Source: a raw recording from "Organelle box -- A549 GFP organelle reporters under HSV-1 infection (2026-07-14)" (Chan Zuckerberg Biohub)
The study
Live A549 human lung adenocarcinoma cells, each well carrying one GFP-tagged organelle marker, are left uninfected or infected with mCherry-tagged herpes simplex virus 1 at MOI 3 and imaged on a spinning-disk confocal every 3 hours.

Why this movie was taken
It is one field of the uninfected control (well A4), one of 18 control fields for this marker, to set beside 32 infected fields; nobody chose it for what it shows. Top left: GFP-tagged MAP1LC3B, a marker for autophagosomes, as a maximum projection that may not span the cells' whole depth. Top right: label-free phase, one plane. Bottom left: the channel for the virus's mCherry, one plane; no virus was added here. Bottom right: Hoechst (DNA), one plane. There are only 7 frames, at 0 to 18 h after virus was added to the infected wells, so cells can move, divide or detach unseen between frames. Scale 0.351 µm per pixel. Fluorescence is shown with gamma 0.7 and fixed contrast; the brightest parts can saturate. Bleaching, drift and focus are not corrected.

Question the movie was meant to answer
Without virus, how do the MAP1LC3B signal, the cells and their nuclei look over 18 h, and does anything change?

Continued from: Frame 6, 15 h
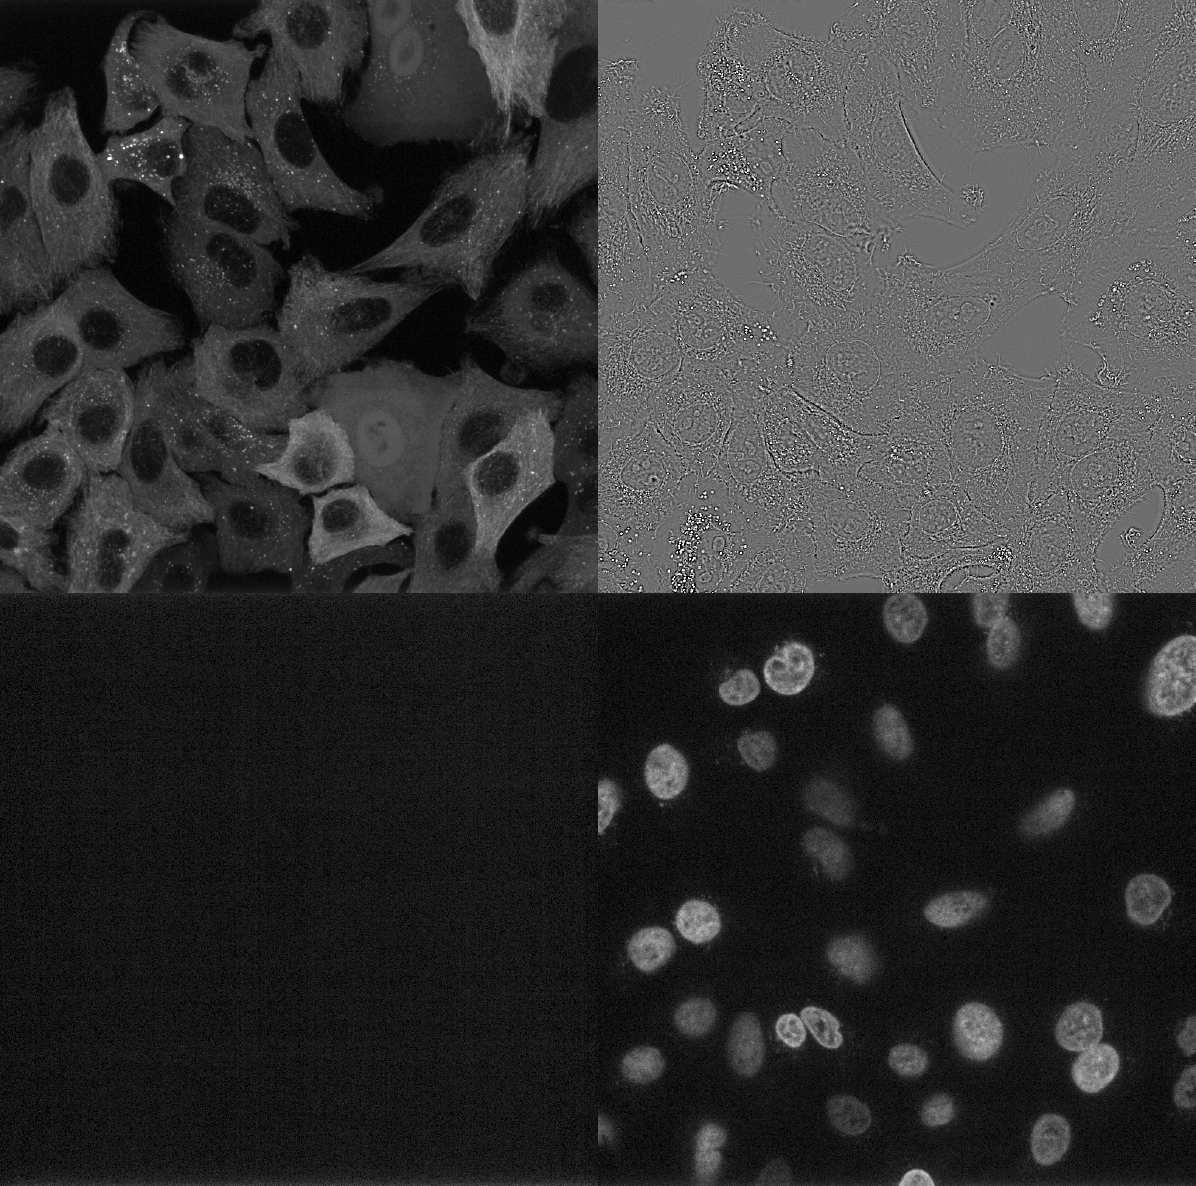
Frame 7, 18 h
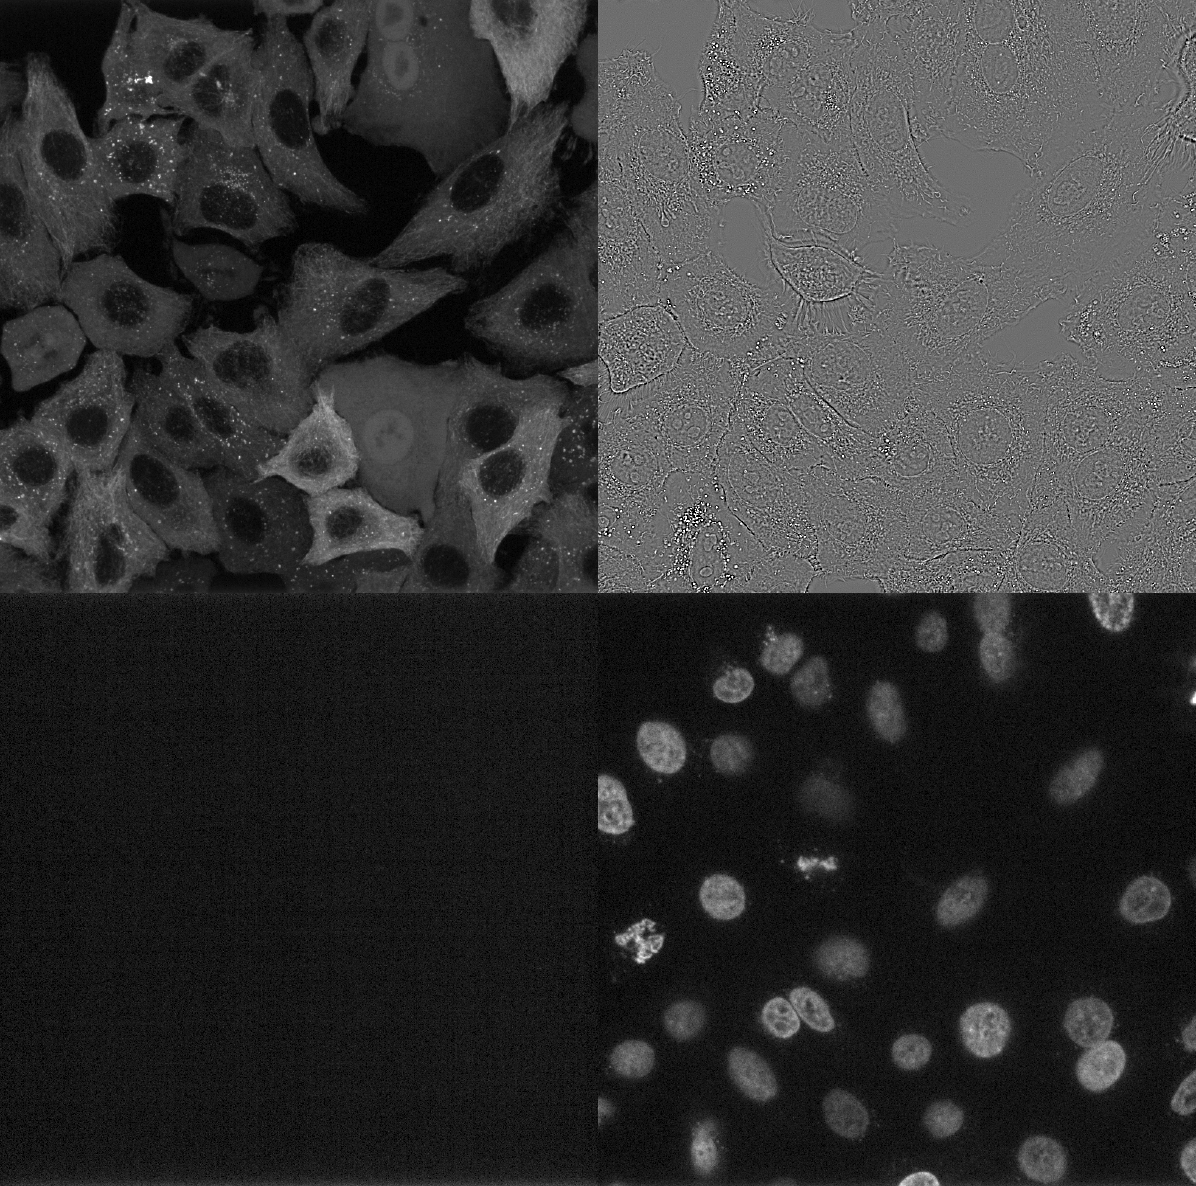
The uninfected population is still cycling at 18 h. The lower of the two central punctate cells has rounded onto retraction fibres with a ragged metaphase plate, and a cell near the left edge, one of the former side-by-side neighbours, has prometaphase-like chromosomes. Both show nearly even LC3B with fewer puncta, matching earlier mitoses. At the right edge, the large nucleus is replaced by very bright condensed chromatin, cut off by the field border, and a rounded cell on retraction fibres, probably a third mitosis.

The deeply indented nucleus is replaced by two smaller ones, so that cell probably divided unseen and the cleft may have been a premitotic change. At the top edge, a cell whose nucleus measured about 210 µm² is replaced by a narrower one with a nucleus of about 105 µm²; it may also have divided, with its sister mostly out of view. In the lower cluster, the rounder nucleus of the close pair looks larger again, while its partner stays elongated and sharp-rimmed; neither is condensed or fragmented, which gives no sign of stress.

Near the top left, the lower granular daughter has spread and its puncta are smaller, while its sister now holds a very bright LC3B cluster of nearly 10 µm². LC3B structures are therefore being remodelled cell by cell, without a population-wide rise; puncta alone cannot report flux. The virus channel remains empty.

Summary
A549 cells hold most GFP-LC3B in a soluble pool and attach some to forming autophagosomes, which appear as puncta until lysosomes clear them. Here most cells kept a diffuse signal with scattered puncta from 0 to 18 h, fitting basal autophagy, while the population kept migrating and dividing until cells covered about 87% of the field, up from 60%. Mitosis was the clearest cyclic change. Cells rounded on retraction fibres, LC3B spread almost evenly, and puncta and fibrous patterns largely disappeared (prometaphase at 3 h, metaphase at 9 h, two mitoses at 18 h). After the 3 h and 9 h mitoses, daughters respread by the next frame or two and again excluded LC3B from their nuclei. Several other divisions fell unseen between frames. The largest LC3B change was local: two granular sisters near the top left, probably born between 9 and 12 h, became strongly punctate at 15 h. By 18 h one had smaller puncta and the other a bright cluster.

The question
The movie answers this partly. Without virus, cells stayed attached and spread outside mitosis, interphase nuclei kept ordinary chromatin texture, and no clear cell death appeared (0 to 18 h). The virus channel stayed empty. LC3B showed no population-wide rise: puncta that stood out from their local background numbered about 28 per 1000 µm² of cell at 0 h and 25 at 18 h. It did change with mitosis (3, 9 and 18 h) and in single cells (15 and 18 h). Infected fields should therefore be compared with mitosis excluded, because rounding, condensed chromatin and diffuse LC3B occur here without virus. Some nuclear sharpness changes, such as 6 versus 9 h, probably reflect focus. One field at 3 h intervals, without a lysosomal block, cannot measure autophagic flux or represent all 18 controls.

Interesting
1. Two large, dim, flat cells hold about 1.1 to 1.4 times more LC3B in their nuclei than in their cytoplasm from 0 h on, with darker internal bodies that may be nucleoli; the upper one appears binucleate once its second nucleus enters the field (partly at 6 h, clearly from 9 h). Neither visibly divided, but a similar dim cell in another control field of this well (field_A_4_4) reached metaphase at 15 h, and by 18 h two daughters with nuclear LC3B had replaced it, so the pattern does not require arrest. Soluble EGFP-LC3 is nuclear-enriched in other cell types [PMC2843706], so altered LC3B retention is plausible; cleaved GFP or autofluorescence remains possible. The pattern is clear; its cause is uncertain. Test with a nucleolar marker, endogenous LC3B staining, GFP-free cells, and EdU with a senescence stain.

2. The sisters with bright LC3B clusters are packed with phase-dense granules inherited from their mother. LC3B may be joining damaged lysosomes or lipid-laden compartments, or autophagosomes may be clearing slowly. The vacuolated cell's daughters are also granular without such bright clusters, so granules alone are not enough; confidence is low to moderate in the link and low in the mechanism. Test with galectin-3, LAMP1 and lipid dyes, and with bafilomycin.

3. The vacuolated cell with an irregular nucleus divided, yet one probable daughter has a constricted, elongated nucleus at 15 and 18 h. Mis-segregation or squeezing by granules could explain it; confidence is low. Test with H2B imaging every few minutes, lamin staining and chromosome FISH.

